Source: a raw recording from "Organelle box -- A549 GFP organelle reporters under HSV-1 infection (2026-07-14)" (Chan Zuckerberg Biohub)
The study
Live A549 human lung adenocarcinoma cells, each well carrying one GFP-tagged organelle marker, are left uninfected or given mCherry-tagged herpes simplex virus 1 (HSV-1) at MOI 3 and imaged on a spinning-disk confocal.

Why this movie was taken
It is one of 50 fields filmed with this marker (32 infected, 18 uninfected), collected to record organelles and cell state over time with and without virus. It was not chosen for what it shows and may be uneventful. This is an infected field, well C4. Top left: GFP-tagged MAP1LC3B, a marker for autophagosomes (maximum projection, which may not span the cells' whole depth). Top right: label-free phase, one plane. Bottom left: the virus's mCherry, which fills infected cells, one plane. Bottom right: Hoechst (DNA), one plane. Seven frames, at 0, 3, 6, 9, 12, 15 and 18 h after virus was added; 0.351 µm per pixel. Cells can move, divide or detach unseen between frames. Fluorescence is shown with gamma 0.7 and fixed contrast; the brightest parts can saturate. Bleaching, drift and focus are not corrected.

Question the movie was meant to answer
Do the MAP1LC3B signal, the viral mCherry, the nuclei and the cells' shape or number change over 18 h after virus is added, and if so when and in which cells?

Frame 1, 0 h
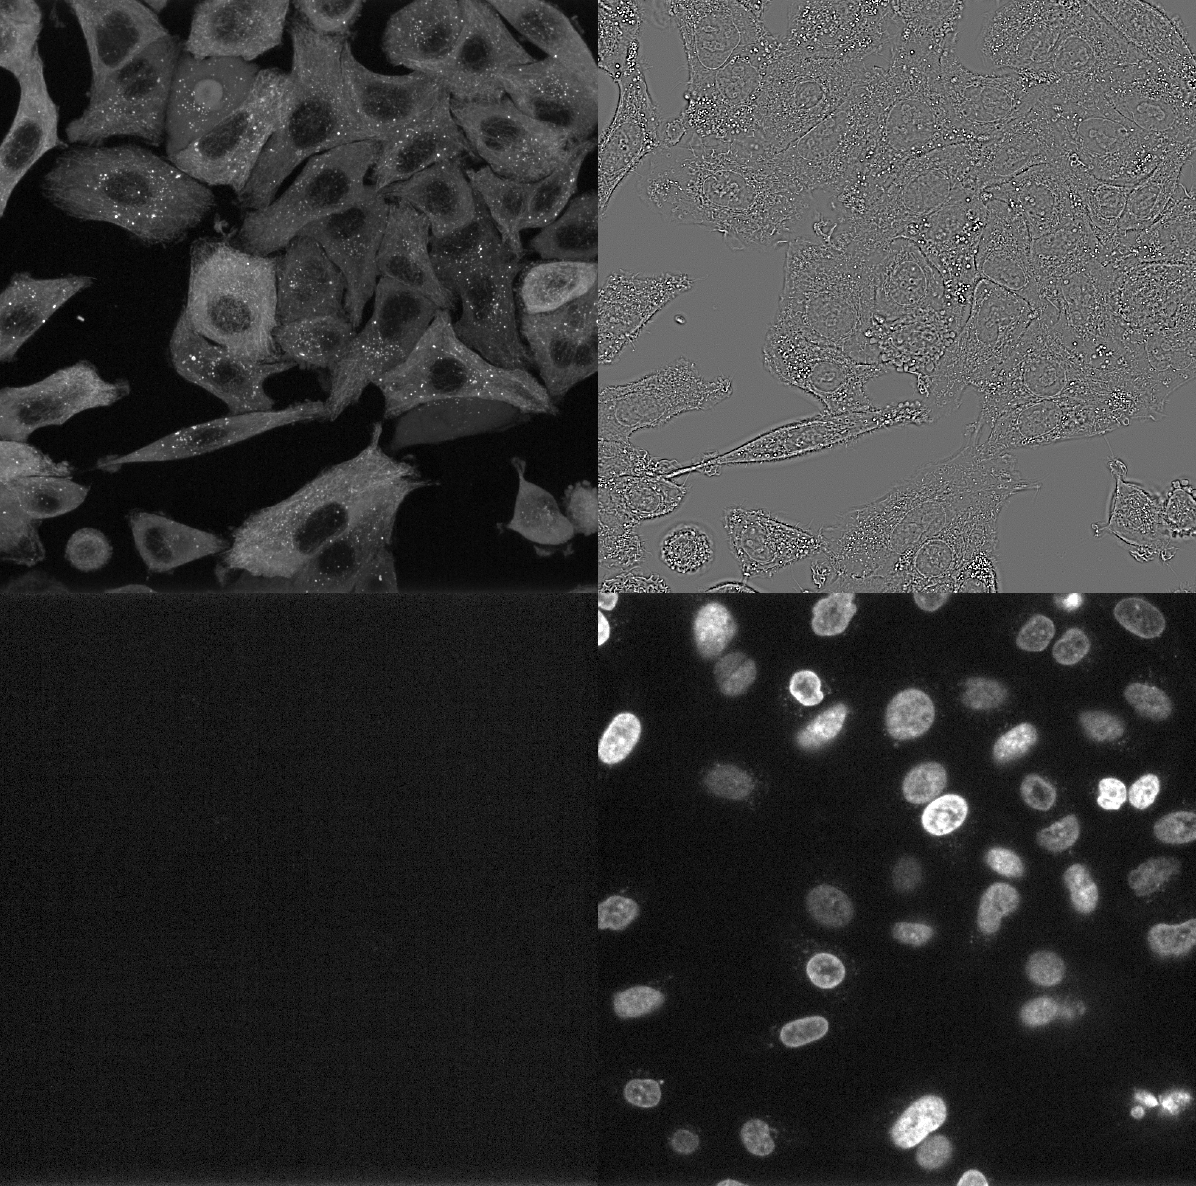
These are A549 cells, a lung adenocarcinoma line that spreads into a flat epithelial sheet, each carrying GFP-MAP1LC3B (LC3). In autophagy, soluble LC3 is conjugated to lipid on growing autophagosome membranes, so a diffuse pool condenses into puncta; fusion with lysosomes then degrades the cargo. Puncta number therefore reflects the balance of formation and clearance, not flux alone. HSV-1 delivers its genome to the nucleus, where it is transcribed and replicated, and in other work its ICP34.5 protein restrains autophagy by binding Beclin 1, with an effect that depends strongly on cell type [PMC9655901]. The experiment asks how LC3, nuclei and cell shape change as mCherry reports viral gene expression.

At 0 h no cell shows mCherry above background, as expected before viral protein has been made. Most cells are spread and touching, with free edges beside open substrate. LC3 is mainly cytosolic, with nuclei darker, and many cells hold scattered puncta, consistent with basal autophagy. Diffuse level and puncta vary between neighbours; one dim cell instead has LC3 concentrated over a compact, Hoechst-bright nucleus. Most nuclei are smooth ovals with textured chromatin, but a retracted pair near the sparse edge has bright, lobed DNA with a small separate body. That fits either early apoptosis or an abnormal recent division, and a single time point cannot separate them.

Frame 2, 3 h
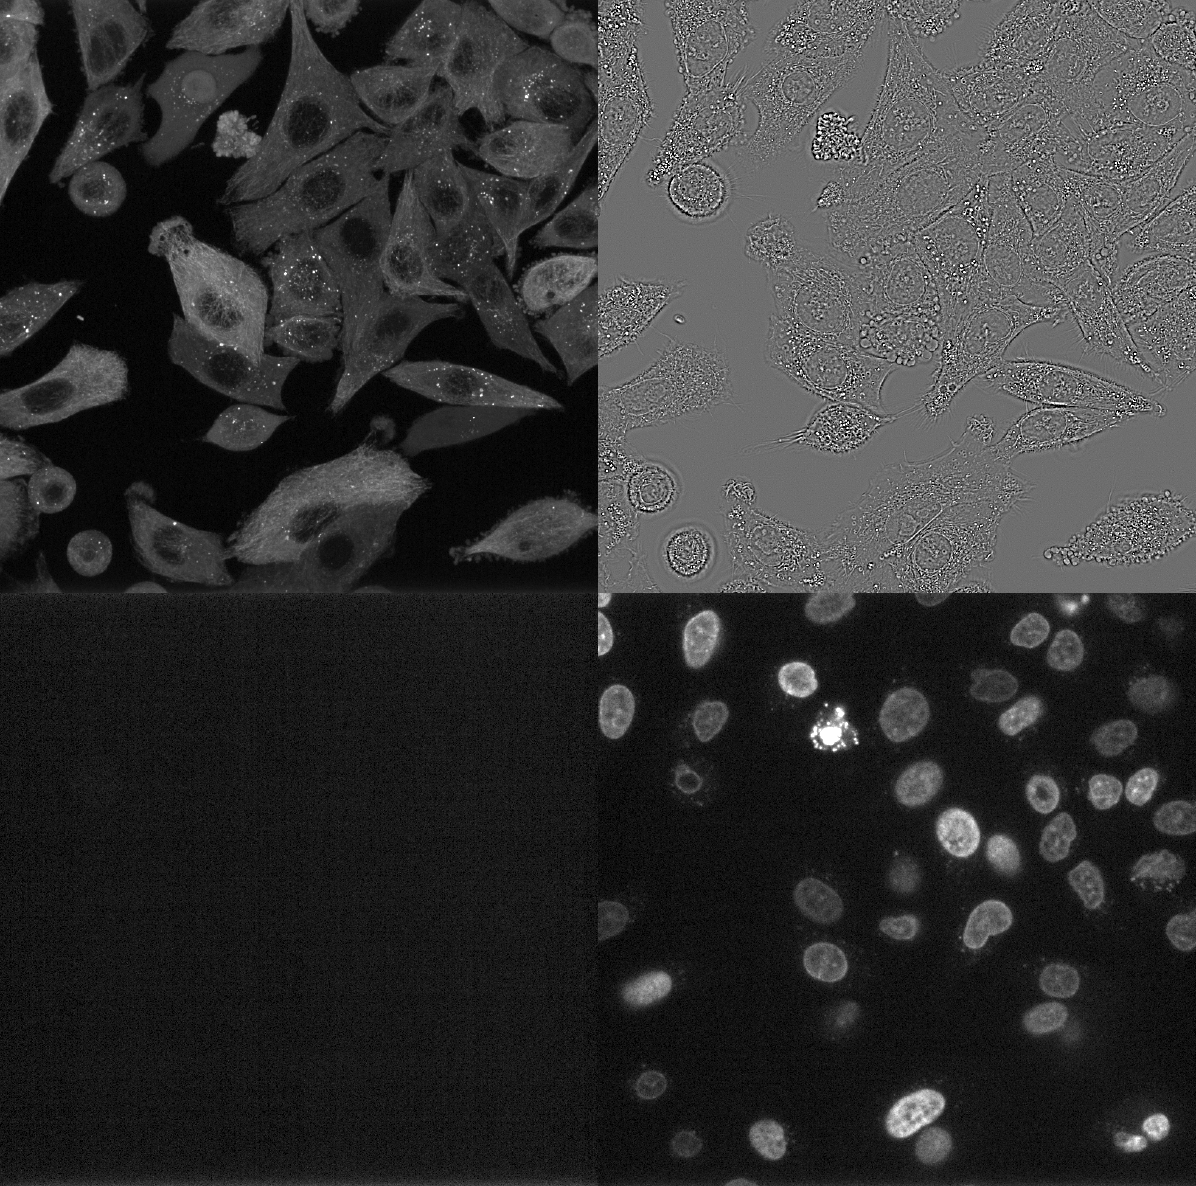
The cells are pulling back from one another while viral mCherry is still almost absent. The sheet has opened around its left side, cell cover has fallen from about 64 to 56% of the field, many cells have narrowed into spindles, and a broadly spread cell at that edge has apparently rounded up. Uninfected fields with this marker gain cover over the same interval, so an early effect of the virus, or of adding it, is more likely than stress shared by all wells. Loss of adhesion and rising actomyosin tension would produce the shape change. That newly rounded cell already carries a trace of mCherry, barely above noise, and is the only one that does; two other round cells have none. Undetected mCherry does not rule out infection, since reporter expression and fluorophore maturation lag entry. The new round cells keep small, rim-stained nuclei rather than condensed chromosomes, which argues against mitosis.

One cell near the gap has shrunk into a blebbed body with intensely condensed, scattered DNA, most likely apoptosis. LC3 puncta persist in many cells, including the rounded one, without a field-wide rise, so autophagosome abundance shows no clear shift.

At the sparse edge, where the pair with lobed DNA lay, there is now one broad cell with two bright nuclear bodies. Its spread shape argues against apoptosis and would fit incomplete division.

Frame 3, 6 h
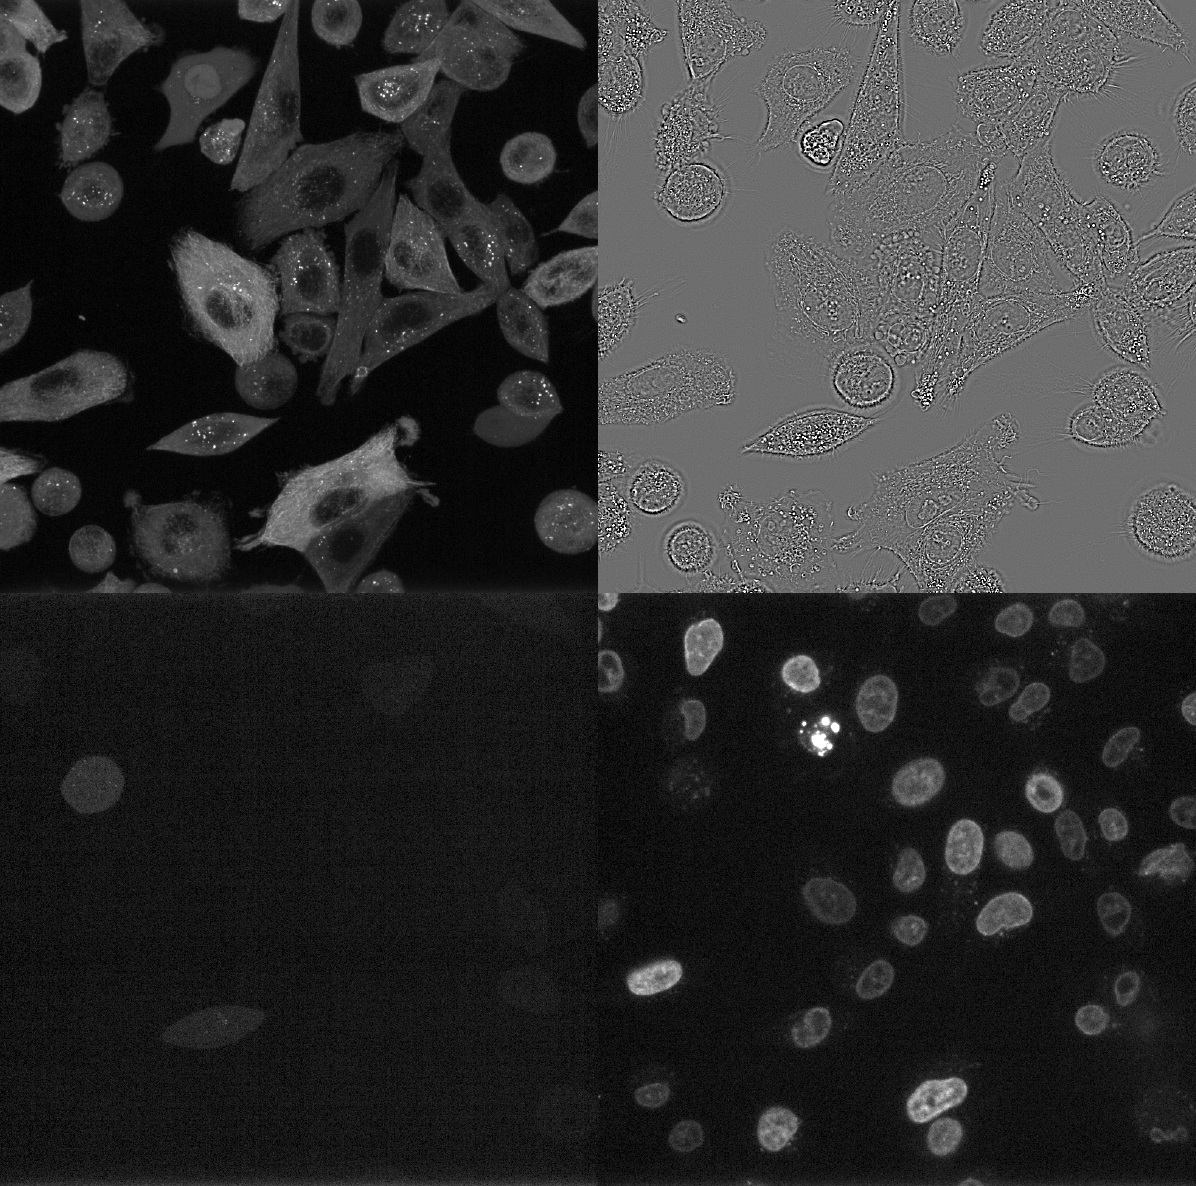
Viral gene expression has now become clear in a minority of cells, at uneven strength. mCherry is strongest in the cell that had already rounded by 3 h, where it has risen roughly tenfold from its first trace, and next in a detached spindle cell, with only faint signal in several others. The first of these suggests that infection contributed to the early rounding, although other round cells remain without detectable mCherry. More cells have now rounded and the sheet has opened on its right side too, while several broad, mCherry-negative cells remain spread.

In the spindle cell and several faint mCherry cells, the nuclei have dark interiors with DNA pushed to the rim. Viral replication compartments displace host chromatin this way [PMC6832731], so genome replication has probably begun, though this is one plane and nucleoli also exclude Hoechst.

LC3 puncta look larger and brighter in the spindle cell and in some faint mCherry cells. That could mean more autophagosomes or slower clearance, but mCherry-negative cells carry puncta too, and rounding stacks them in projection. The apoptotic cell near the gap remains condensed and lacks mCherry.

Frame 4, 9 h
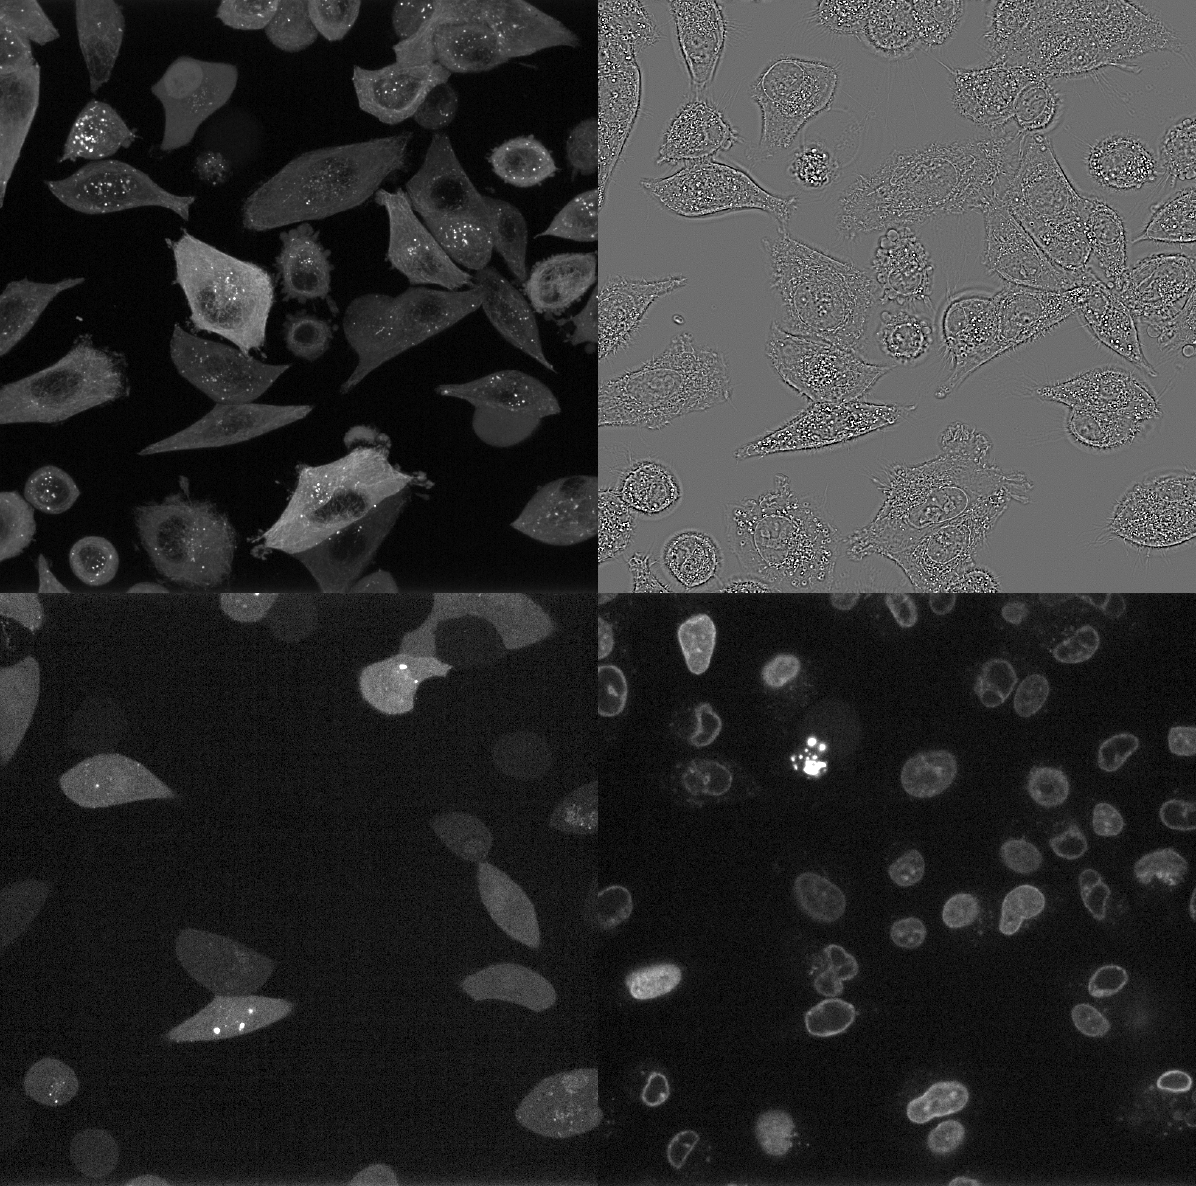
Viral gene expression has spread from a minority to perhaps half of the cells and strengthened in those already expressing it, though mCherry levels still differ widely between neighbours. The DNA-rim, dark-centred nucleus is now common and mostly tracks mCherry, while large mCherry-negative cells keep evenly textured nuclei; this strengthens the replication-compartment reading. In the spindle cell and one upper-right cell, bright mCherry foci overlie the nucleus, possibly tagged viral protein gathering at assembly sites.

Rounding was not terminal: the early mCherry-positive round cell has re-spread into a teardrop, as has another round cell, now faintly positive.

LC3 does not follow infection simply. The spindle cell has lost most of its large puncta, whereas the re-spread teardrop cell retains them and some broad mCherry-negative cells have gained them. Late viral suppression of autophagy or faster clearance could explain the loss.

The apoptotic cell has dimmed in LC3 beside a faint, swollen bleb, probably secondary necrosis.

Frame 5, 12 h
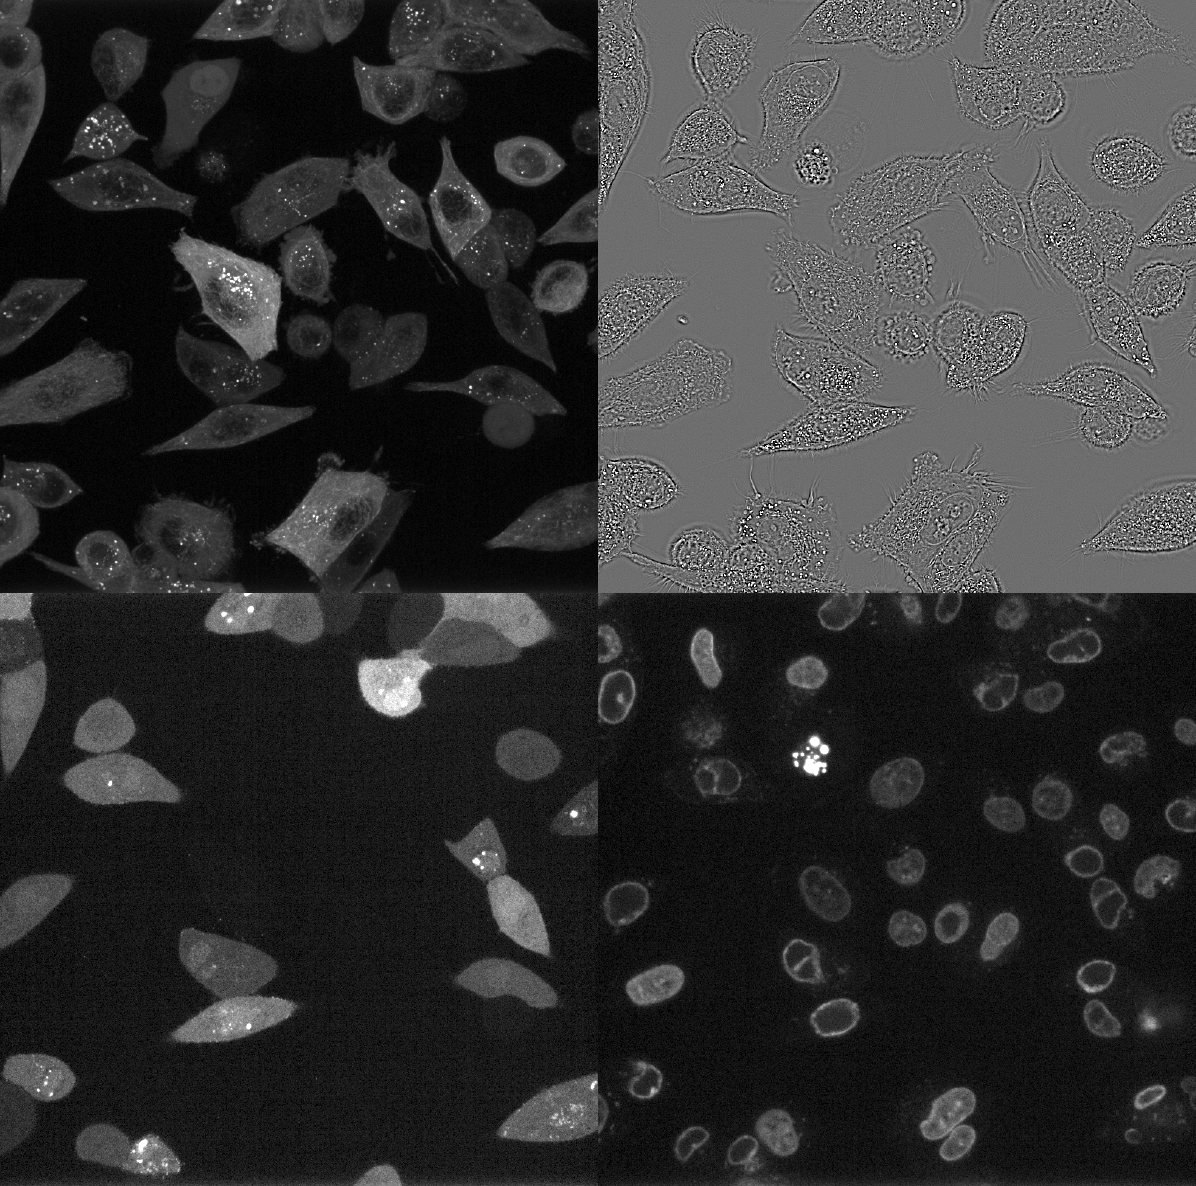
Viral expression continues to build unevenly: mCherry is brighter in most cells that already had it and now clear in several that were barely positive, including the small cell packed with LC3 puncta near the apoptotic body. Nuclear mCherry foci have appeared in more cells, and dark-centred, rim-stained nuclei persist beneath much of the signal, consistent with advancing replication and possibly capsid assembly.

LC3 is diverging between cells. The teardrop cell, cited at 9 h for retaining large puncta, now has somewhat fewer and fainter ones; a small cell on the right also loses its bright cluster as mCherry and nuclear foci rise, and the spindle cell stays nearly free of puncta. This strengthens a link between later infection and puncta loss, but the newly positive small cell keeps its puncta, so timing differs or the link is loose. Puncta enlarge in the LC3-bright cell, probably through autophagosome accumulation or fusion. This cell is no longer safely uninfected: its mCherry is at most a trace above the surroundings, and a few mCherry specks dot its margin.

Shape remains reversible: an mCherry-positive round cell has elongated, while a broad mCherry-negative pair has contracted. No wave of lysis is visible.

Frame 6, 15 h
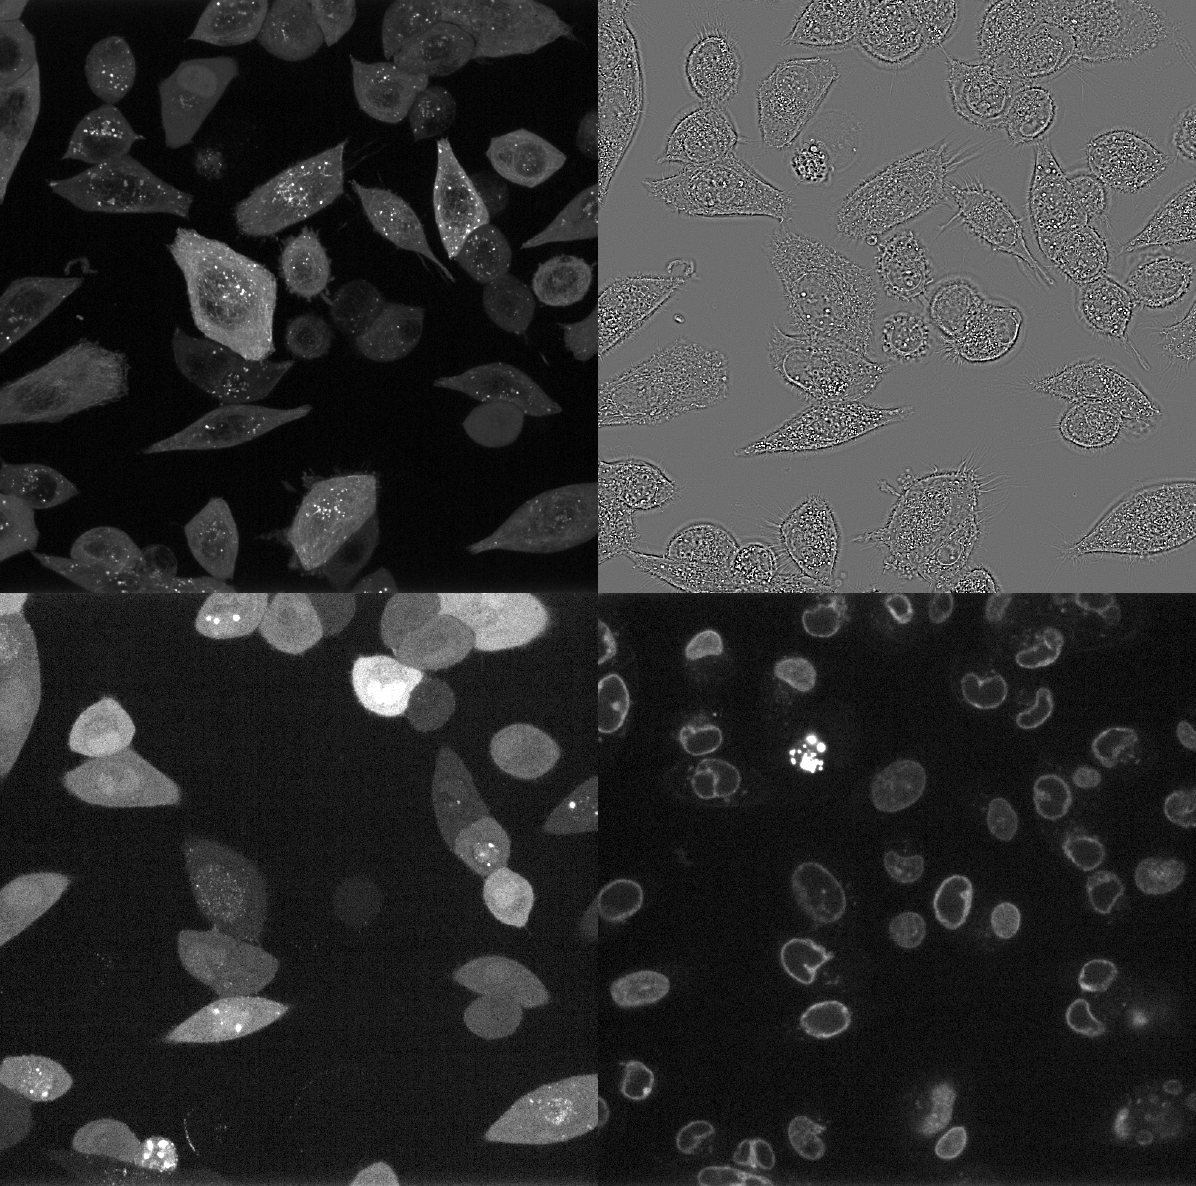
Viral expression is now reaching cells that had held out, so infection is asynchronous rather than confined to an early group. The LC3-bright cell, with at most a trace at 12 h, now has weak but clear mCherry with many fine specks over its nucleus, perhaps newly forming viral assemblies; its enlarged LC3 puncta have become smaller and more scattered. That puncta build-up had begun while mCherry was undetectable, and may have been an early response to infection rather than an uninfected state. One of the contracted pair also turns weakly positive.

The slender LC3-bright cell on the right becomes positive as its nucleus becomes rim-stained, yet its puncta brighten. The small cell that kept its puncta at 12 h now has fewer as its mCherry doubles, which fits later loss, but the long-infected spindle cell is regaining puncta, so loss is not a fixed end state. A broad central cell without mCherry gains many puncta while its chromatin stays textured, so accumulation alone does not identify infection.

mCherry specks now line the margins of a few cells without clear internal mCherry, probably released virions or debris. One of these, a spread cell at the lower edge, has retracted into a narrow shape. Most infected cells remain intact, with no widespread lysis.

